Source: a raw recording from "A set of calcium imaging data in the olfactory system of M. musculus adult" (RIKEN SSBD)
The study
In vivo two-photon GCaMP imaging of sensory neuron cell bodies, their axon terminals in glomeruli, and mitral/tufted cells in adult mice. The collection was made to compare activity during nasal airflow (natural breathing, artificial sniffing or continuous flow) and during odors at several dilutions.

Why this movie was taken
It is one trial from a tracheotomized living mouse given acetophenone 1:100 (inferred from the label) for 12 s under artificial sniffing, one cycle per 0.6 s (inferred). GCaMP3, brighter when calcium rises, is in mitral/tufted cells, probably dendrites in glomeruli (inferred). Both panels show the same 509 x 24 µm strip, 0.66 µm per pixel, enlarged 3x. Top: fluorescence, gamma 0.8. Bottom: dF/F against the mean of 48-53 s, blurred; black no change, red +30%, yellow +80%, white +150% or more, blue -25%, cyan -50%. 264 frames, 0.106 s apart, each the mean of 3 scans, cover 48.0-75.9 s of an 81 s recording. Stimulus times were not recorded; onset near 55 s is inferred from other trials of the series. There is no motion or bleaching correction, so drift can mimic signal.

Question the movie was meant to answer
Does fluorescence change along the strip around the odor period, where, in which direction, and with what timing relative to the odor and sniff cycles?

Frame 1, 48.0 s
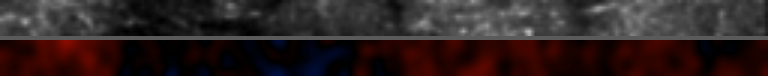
Mitral and tufted cells are the olfactory bulb's output neurons, and each sends its main dendrite into a single glomerulus. There the tuft receives glutamate from the axons of sensory neurons that share one odorant receptor, while periglomerular and short-axon cells add inhibition. GCaMP3 in the mitral/tufted cells brightens as calcium enters through synaptic receptors and voltage-gated channels. In other cells it brightens within about 0.06 s and fades over about 0.2 s (PMC4630588, heart cells), so it follows excitation quickly and outlasts it. In this strip, brighter, finely mottled stretches separated by dimmer gaps are probably dendritic tufts in neighbouring glomeruli.

Because the mouse breathes through a tracheotomy, the experimenter controls nasal airflow. Acetophenone drawn in by artificial sniffs should excite some glomeruli and perhaps suppress others. Airflow alone can also drive these cells: in other work about half of all glomeruli showed airflow-induced responses in sensory axons, and even more did in mitral cell dendrites (reviewed in PMC13116878).

The odor is presumably still about 7 s away, and the tufts are at rest but not silent. The brighter stretches sit slightly above their own baseline means, by roughly 4-8%, while a dimmer stretch between them is at its mean, with patches just below it. This could be one phase of sniff-driven or spontaneous calcium activity, but one frame cannot separate that from noise or tissue drift.

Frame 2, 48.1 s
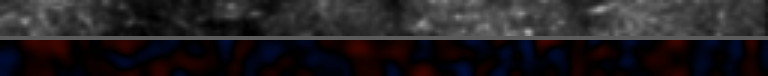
The mitral/tufted tufts are now close to their mean calcium level. The 4-8% elevation over the brighter stretches has almost gone within 0.1 s. What remains is a fine patchwork of rises and dips of a few percent that ignores the borders of the presumed glomeruli. That could be noise around a steady baseline, or the moment when a changing signal crosses its mean.

A drop this quick does not rule out calcium. If the tufts rest with raised calcium, a short pause in their input could cost several percent of brightness in 0.1 s, since GCaMP3 can fade over about 0.2 s. A brief shift of the tissue in depth, from heartbeat or a sniff, could also dim several tufts together without displacing their mottled pattern sideways. The darkest stretch, between the near-end tufts and the middle glomerulus, did not change, which counts slightly against a shift of the whole tissue. Only a repeat about every 0.6 s would point to sniffing, and even that could include sniff-locked movement.

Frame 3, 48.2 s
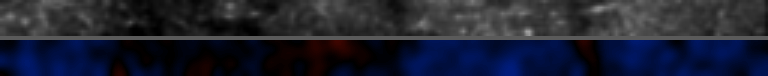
The same tufts that began above their mean have now fallen about 6-7% below it, while the dimmer glomerulus between them is barely above. The opening pattern has therefore reversed in about 0.2 s, and its borders again follow the presumed glomeruli, including the narrow gap between two of the brighter ones. The state at 48.1 s was thus probably the moment the signal crossed its mean.

Half a sniff cycle is 0.3 s, so a peak-to-trough swing this quick could fit airflow-driven activity, with the middle glomerulus perhaps in a different phase, as seen among mitral/tufted cells in other work. Being below a mean that itself averages many sniffs would then be a trough, not proof of inhibition. A fall of this size is fast for GCaMP3 but not beyond it, so calcium and pulsing of the tissue in depth both remain possible. A return of the brighter stretches near 48.6 s would support a sniff-locked rhythm of either kind.

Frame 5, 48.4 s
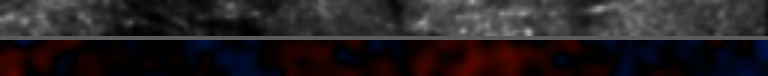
The mitral/tufted tufts are leaving their trough, but not all together. The brightest glomerulus had already begun to recover by 48.3 s, from 7% to 4% below its mean, and now sits about 5% above it. The tufts at the near end of the strip were still at their low, about 8% below, at 48.3 s and then rose quickly to 2-3% above. The far-end glomerulus, beyond the narrow gap, has only climbed back to about its mean.

The middle, dimmer glomerulus is about 2% above its mean and has not dropped while the others recover, so the mirror-image relation suggested at 48.2 s is at best inexact. Staggered recovery is what glomeruli with different sniff phases would show, and a rise within 0.1-0.2 s is well within reach of GCaMP3. Tissue moving in depth could still do this if it tilts or if the tufts differ in shape, and the changes are small.

The upswing fits a cycle of about 0.6 s so far, but less than one cycle has been seen. Presumably no odor is present yet, so any sniff drive would come from airflow alone.

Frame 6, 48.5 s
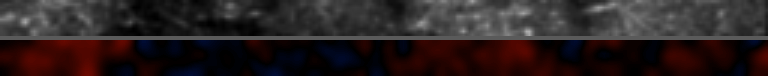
The tufts have nearly completed a cycle: the bright glomeruli are above their means again while the dim middle one has slipped back to about its mean, much as at 48.0 s. About 0.5 s has passed, so this is the return predicted near 48.6 s and fits one 0.6 s sniff. It is still a single cycle.

The glomeruli reached this state in sequence. The brightest rose first and has now levelled off near 5%, the near-end tufts have climbed further to about 8% across their whole width, and the far-end glomerulus has only now crossed its mean, to about 2% above. The middle glomerulus lost about 2% as the others rose, so its opposed phase partly holds, with a lag.

Airflow-driven input reaching glomeruli at different latencies, with inhibition perhaps delaying the middle one, could produce this. Sniff-locked tissue movement would repeat at the same period, so rhythm alone cannot establish calcium activity.

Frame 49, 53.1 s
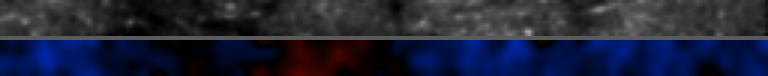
The mitral/tufted tufts have kept the same rhythm. The bright glomeruli are now about 8-10% below their means and the middle one about 4% above, simply the opposite phase from 48.5 s. Over some eight cycles the period is 0.60 s, matching the artificial sniff, and the order holds: the near-end tufts lag the brightest glomerulus by about 0.04 s and the far-end tufts by about 0.06 s. The middle glomerulus swings by only about 2%, rising as the others fall and peaking about 0.2 s ahead of the brightest.

A repeatable lag for each glomerulus fits airflow-driven input, with different latencies or inhibition. The near-end tufts rise in about 0.25 s and fall in about 0.35 s, a mild asymmetry of the kind a calcium indicator gives. Whole-tissue movement now looks less likely as the main cause: the darkest stretch, which holds its own small bright structures, varies by less than 1% with the sniff, while the neighbouring tufts scale in brightness without shifting sideways. Local tilt cannot be excluded.

The average level of the brightest, middle and near-end tufts is steady, while the far-end level wanders up and down by about 2%. This is the background against which any acetophenone response must be judged.

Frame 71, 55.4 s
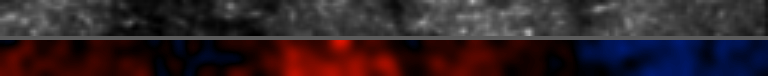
The middle glomerulus has probably begun to respond to acetophenone. Its mitral/tufted tufts were slightly below their mean at 55.3 s, then rose across the whole glomerulus by about 15%, locally 20%, within 0.1 s, well beyond their usual swing of about 2%. The same mottled structures brightened in place, so no sideways shift explains it.

The rhythm also broke. The cycle that began near 54.9 s ran in its usual order, and by 55.3 s the near-end tufts and brightest glomerulus were sinking toward a trough due near 55.5 s. Instead both rebounded to about 5% above their means, roughly 0.2 s early, while the far-end glomerulus kept falling to about 6% below.

Odor-bound receptors probably drive the sensory axons harder and sooner in the sniff than airflow alone, giving an earlier glutamate input. The far-end fall may be only its normal trough, not inhibition; that glomerulus had also drifted down beforehand, to a sniff average about 6% below its mean by 54 s, presumably before any odor arrived. With one frame, an abrupt tissue movement remains possible, so the next sniffs must confirm it.

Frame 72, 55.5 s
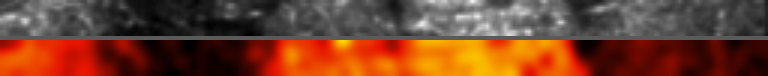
Acetophenone has now probably recruited three groups of mitral/tufted tufts strongly within one sniff. In 0.1 s the brightest glomerulus jumped from about 5% to roughly 55% above its mean, overtaking the middle one, which led at 55.4 s and now stands near 45%. The near-end tufts reached about 35%. These values are several times the usual airflow swing, and the mottled structures brightened in place.

The dim stretch beside the near-end tufts has risen only about 3%, and the strong rise stops sharply at the gap before the far-end glomerulus. Whole-field movement would hardly respect those borders, so the movement explanation I left open is much weaker.

The far-end tufts climbed from about 6% below to 10% above. That step of some 16% is larger than the 6% or so of an airflow upstroke, so odor may be starting to drive them too, later and more weakly, and their low at 55.4 s was probably a normal trough rather than inhibition. Different receptor sensitivities probably set each glomerulus's latency and strength, with dendritic calcium entry following the synchronized glutamate input.

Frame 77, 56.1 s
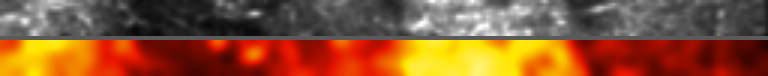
Acetophenone now drives the tufts over a full sniff, and each glomerulus follows its own time course. The brightest glomerulus climbed to about 100% above its mean by 55.7 s, sagged to roughly 70% at 56.0 s and is rising again at 56.1 s, one cycle after its 55.5 s jump. The near-end tufts built up a little more slowly to about 74% at 55.8 s and sagged to 62%. The middle glomerulus, which led, peaked first, at about 53% at 55.6 s, and fell to near 30%. Faster inhibition or briefer receptor input could explain its early peak.

None of them returns to baseline between sniffs, so calcium and the indicator probably carry over from one 0.6 s cycle to the next.

The far-end tufts reached about 30% at 55.6-55.7 s, then fell to about 16%. This exceeds their airflow swing, so odor probably drives them too, although out-of-focus light may contribute.

The dim stretch has risen diffusely to about 15% and stays there while its neighbours sag, so light spilling from them is not the main source. Its low fluorescence over an unsubtracted detector offset makes that rise look smaller than it is. Within it, two compact structures, perhaps single tufted-cell bodies or dendrites, rose to about 50%; one holds and the other is already fading to about 35%.

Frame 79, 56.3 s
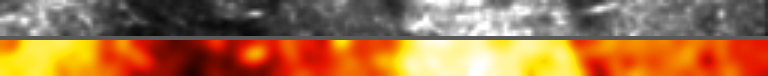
The second odor-laden sniff is now adding calcium to tufts that never cleared the first. The brightest glomerulus climbs from about 80% to 120% above its mean, locally 140%, passing its first-sniff peak, and the near-end tufts rise from about 64% to 82%. Summation in a slow indicator would do this, as would stronger receptor input as acetophenone builds up in the nose.

The far-end tufts change most in proportion, from about 17% to 46%, most of it within 0.1 s. The rise reaches the end of the strip, well away from the brightest glomerulus, so stray light is unlikely to be the main cause. These tufts are probably driven by odor too, and they no longer clearly trail the others as they did under airflow alone.

The middle glomerulus regains only about 10%, patchily, to about 40%, below its first peak; inhibition or receptor adaptation may be limiting it. It now rises in step with its neighbours instead of opposing them, as expected if odor, not airflow, sets its timing.

The dim stretch holds near 15% without following this upstroke, apart from one compact structure that brightens slightly, which argues against both whole-tissue movement and stray light.

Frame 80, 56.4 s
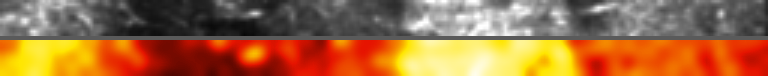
The second odor-laden sniff appears to have delivered most of its excitation, and the tufts are now holding or just starting to lose calcium. The brightest glomerulus eases from its 120% peak to roughly 110% above its mean, and the near-end tufts from 82% to about 77%. Such a shallow decline fits receptor input fading within the sniff while GCaMP3 and residual calcium keep the signal high.

The far-end tufts hold at about 43%, so their jump at 56.3 s was not a one-frame flicker, which supports real odor drive there. The middle glomerulus is already slipping back toward 30%, so its second gain was brief as well as small. Inhibition or receptor adaptation remains a guess.

The dim stretch is still 15-20% above its mean, with one compact structure inside it near 60%. Its level has barely moved since 55.8 s, through a trough and a second upstroke in its neighbours, so it seems to hold slowly changing calcium rather than sniff-by-sniff excitation. Cell bodies or dendrites between glomeruli could behave this way, but the structures cannot be identified here.

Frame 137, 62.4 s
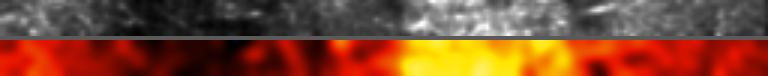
The odor response has settled to a lower level about 7 s after onset, with acetophenone presumably still on. Comparing peaks, the near-end tufts have lost about half their rise (82% to 42%), while the brightest glomerulus falls from 120% to about 95% and the far-end tufts from 46% to about 34%. The swing within each sniff, however, is as large as in the first seconds, so what has been lost is mainly the sustained part of the signal. Unequal losses argue against bleaching or drift alone. Sensory neuron adaptation, inhibition of their terminals or postsynaptic inhibition could each contribute; in other work, declining glomerular output has been traced to the periphery (PMC4585128) and, with repeated odor, to the bulb itself (PMC8474650).

Each sniff still re-excites the tufts: the brightest glomerulus climbs from about 46% to 95% in 0.2 s, then declines. The far-end tufts fall to about 9% at the trough, still above the below-mean troughs of airflow alone, so some calcium carries over. They now follow the brightest glomerulus within a few hundredths of a second, so odor has almost abolished their airflow lag.

The middle glomerulus cycles from about 10% to 29%, in step with its neighbours, so it is paced by odor sniffs and its early decay did not continue to baseline. The dim stretch has faded to about 6%, with little pulse; one compact structure there persists at about half its former rise.

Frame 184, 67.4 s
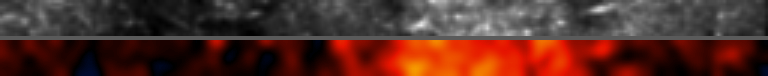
The odor response is near a plateau, with each sniff re-exciting the mitral/tufted tufts almost as strongly as 5 s earlier. Peaks at 67.0-67.1 s compare with those at 62.2-62.4 s as follows: about 85% against 95% above the mean in the brightest glomerulus, 33% against 42% in the near-end tufts, and little change at the far end (32%) and in the middle glomerulus (30%). Most of the adaptation or inhibition therefore probably developed before 62.4 s, with a slower decline continuing in the first two.

The present low falls where a sniff trough is due, so it is not yet evidence of odor offset, although a 12 s odor would end about now. In 0.3 s the near-end tufts fell to about 5% and the far-end tufts to 9%, whereas the brightest glomerulus kept nearly half its rise. With the same indicator in all of them, this suggests that input or calcium outlasts the sniff there.

The middle glomerulus has dropped with the others to about 12%, so its patchy signal is also sniff-driven rather than steadily raised. The compact structure in the dim stretch now brightens to about 20% around the sniff peak and falls to 5-10% between, so its activity is no longer sustained.

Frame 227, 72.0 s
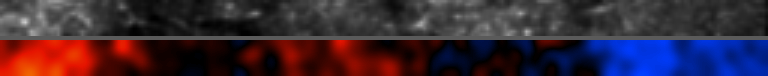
The acetophenone response has ended, leaving the glomeruli in different after-states. No odor-sized pulse followed the 67.1 s peak in the brightest glomerulus, about 12 s after onset. Its tufts decayed below their mean by 68 s, missed about one sniff, and since 68.8 s have cycled from about 10% below to 3% above, close to their airflow rhythm before odor.

The far-end tufts dropped to 16-21% below their mean and lost their pulse almost completely; a 2% ripple is only now returning. They had slipped about 6% before odor, but the further fall began at offset. Since the baseline included airflow-driven calcium, sensory neuron adaptation, or inhibition of their terminals or the tufts, could explain it. Sniffing clearly continues next door, so the lost pulse was activity rather than movement.

The near-end tufts never stopped. They peaked again at 67.6 s while the other two were decaying, and now swing from about 8% to 38%, well above their airflow range before odor. The middle glomerulus fell just below its mean at 68.0 s, then rebounded over several sniffs to 22-24% by 69-70 s, and is fading to peaks of 16%, in step with the near-end tufts. Airflow thus excites both more than before. Residual odor is possible, and other work saw small transients after odor that probably reflected incomplete clearance (PMC6597857). But the most strongly excited glomerulus shows no such drive, and the middle one grew before it faded, so lasting sensitization or release from inhibition is at least as likely.

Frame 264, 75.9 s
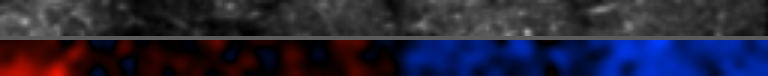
About 4 s later, the tufts are partway back to their airflow-driven state. The far-end tufts, nearly pulseless at 72.0 s, again rise from about 18% below their mean to 9% below and then sink, a swing close to that before odor although the level is still low. They peak at 75.5-75.6 s, just after the brightest glomerulus, as they did before odor. A returning pulse with its old lag suggests that sensory input is recovering from adaptation or inhibition.

The near-end tufts still swing from about 5% to 35%, with no sign of decline over these 4 s, so their enhanced drive persists. Residual acetophenone or lasting sensitization could explain it, but a steady effect fits gradual clearance of odor less well. The brightest glomerulus cycles from about 13% below its mean to near it, so the present low is a sniff trough, not a new suppression.

The middle glomerulus has faded from peaks of 16% to about 10%, with troughs at its mean, and still rises and falls with its neighbours as it has since the odor began, not against them as under airflow before. Odor may have left its balance of excitation and inhibition altered, although tissue movement could contribute to so small a swing.

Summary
Mitral/tufted cells collect glutamate from receptor-specific sensory axons in glomeruli, and local interneurons shape that input. GCaMP3 reports their calcium, here probably in dendritic tufts. Before odor (48.0-55.3 s), bright glomeruli swung about 5-10% either side of their means every 0.60 s with repeatable lags, while the middle, dimmer one swung about 2% in a roughly opposed phase. This fits airflow drive, although local sniff-locked movement could contribute.

At 55.4-55.5 s acetophenone probably excited the middle glomerulus first, then the brightest and near-end ones; the far-end tufts followed about 0.1 s later and more weakly. By 56.3 s rises were about 120% in the brightest, 80% near-end and 45% far-end, and all the tufts pulsed nearly in step. By 62.4 s peaks had fallen unequally while the pulse within each sniff kept its size, so mainly the sustained part was lost. The last odor-sized peak in the brightest glomerulus came at 67.1 s. Afterwards the brightest glomerulus missed about one sniff and resumed its airflow rhythm, the far-end tufts stayed below baseline and nearly pulseless, the near-end tufts kept pulsing above baseline, and the middle glomerulus rebounded to about 24% before fading.

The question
The movie answers most of it. Fluorescence clearly rises for about 12 s, matching the expected odor duration. The strong increase respects glomerular borders (55.5 s), is largest in the brightest glomerulus (56.3, 62.4 s) and pulses at the sniff period. The dim stretch rises by about 15% within 0.3 s and fades over several seconds with almost no pulse; its low light over an uncorrected detector offset understates that change. The far-end tufts fall clearly below baseline only after the odor (72.0, 75.9 s), apart from a slip of about 6% before it; no glomerulus was clearly suppressed during it. Three companion trials of the same field (6, 8 and 10) repeat the onset order, plateau and after-effects, so these are not drift in one trial.

Timing relative to the odor remains inferred because valve times are missing. Without a sniff trace, absolute sniff phase is unknown. Movement is unlikely to make most of the airflow rhythm: the dim stretch hardly varies with the sniff, and the far-end pulse vanished after odor while sniffing continued. Local tilt cannot be fully excluded.

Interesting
1. The two ends of the strip keep opposite after-effects: far-end tufts lose and then largely regain their airflow pulse, while near-end tufts pulse almost twice as strongly as before. Adaptation or inhibition may act at one, and sensitization, disinhibition or residual odor at the other. I am confident of the difference, which recurs in the companion trials from similar near-end and far-end starting levels, but less of its cause; the steady near-end pulse and the lack of extra drive in the brightest glomerulus make residual odor less convincing. Imaging sensory terminals and tufts together, with odor concentration measured in the nose, would test this.

2. The middle glomerulus leads, peaks within the first sniff and decays to a sniff-locked plateau. It is roughly opposed to its neighbours before odor, in step with them from the second odor sniff to the end, and rebounds after offset. Rapid inhibition or brief receptor input could explain the early peak, and release from inhibition the rebound. The early peak and rebound recur in the companion trials; the phase change is clear here but small before odor. Local GABA-receptor block, alongside terminal imaging, would help.

3. The dim stretch and its compact structures carry a slower signal. The diffuse rise hardly follows the sniff, so it is not simply light spilling from neighbours. One compact structure first stays raised, then brightens mainly around sniff peaks; another fades within a few seconds. They may be tufted-cell bodies or dendrites outside the responding tufts. This is suggestive; sparse labelling and a depth stack could identify them.

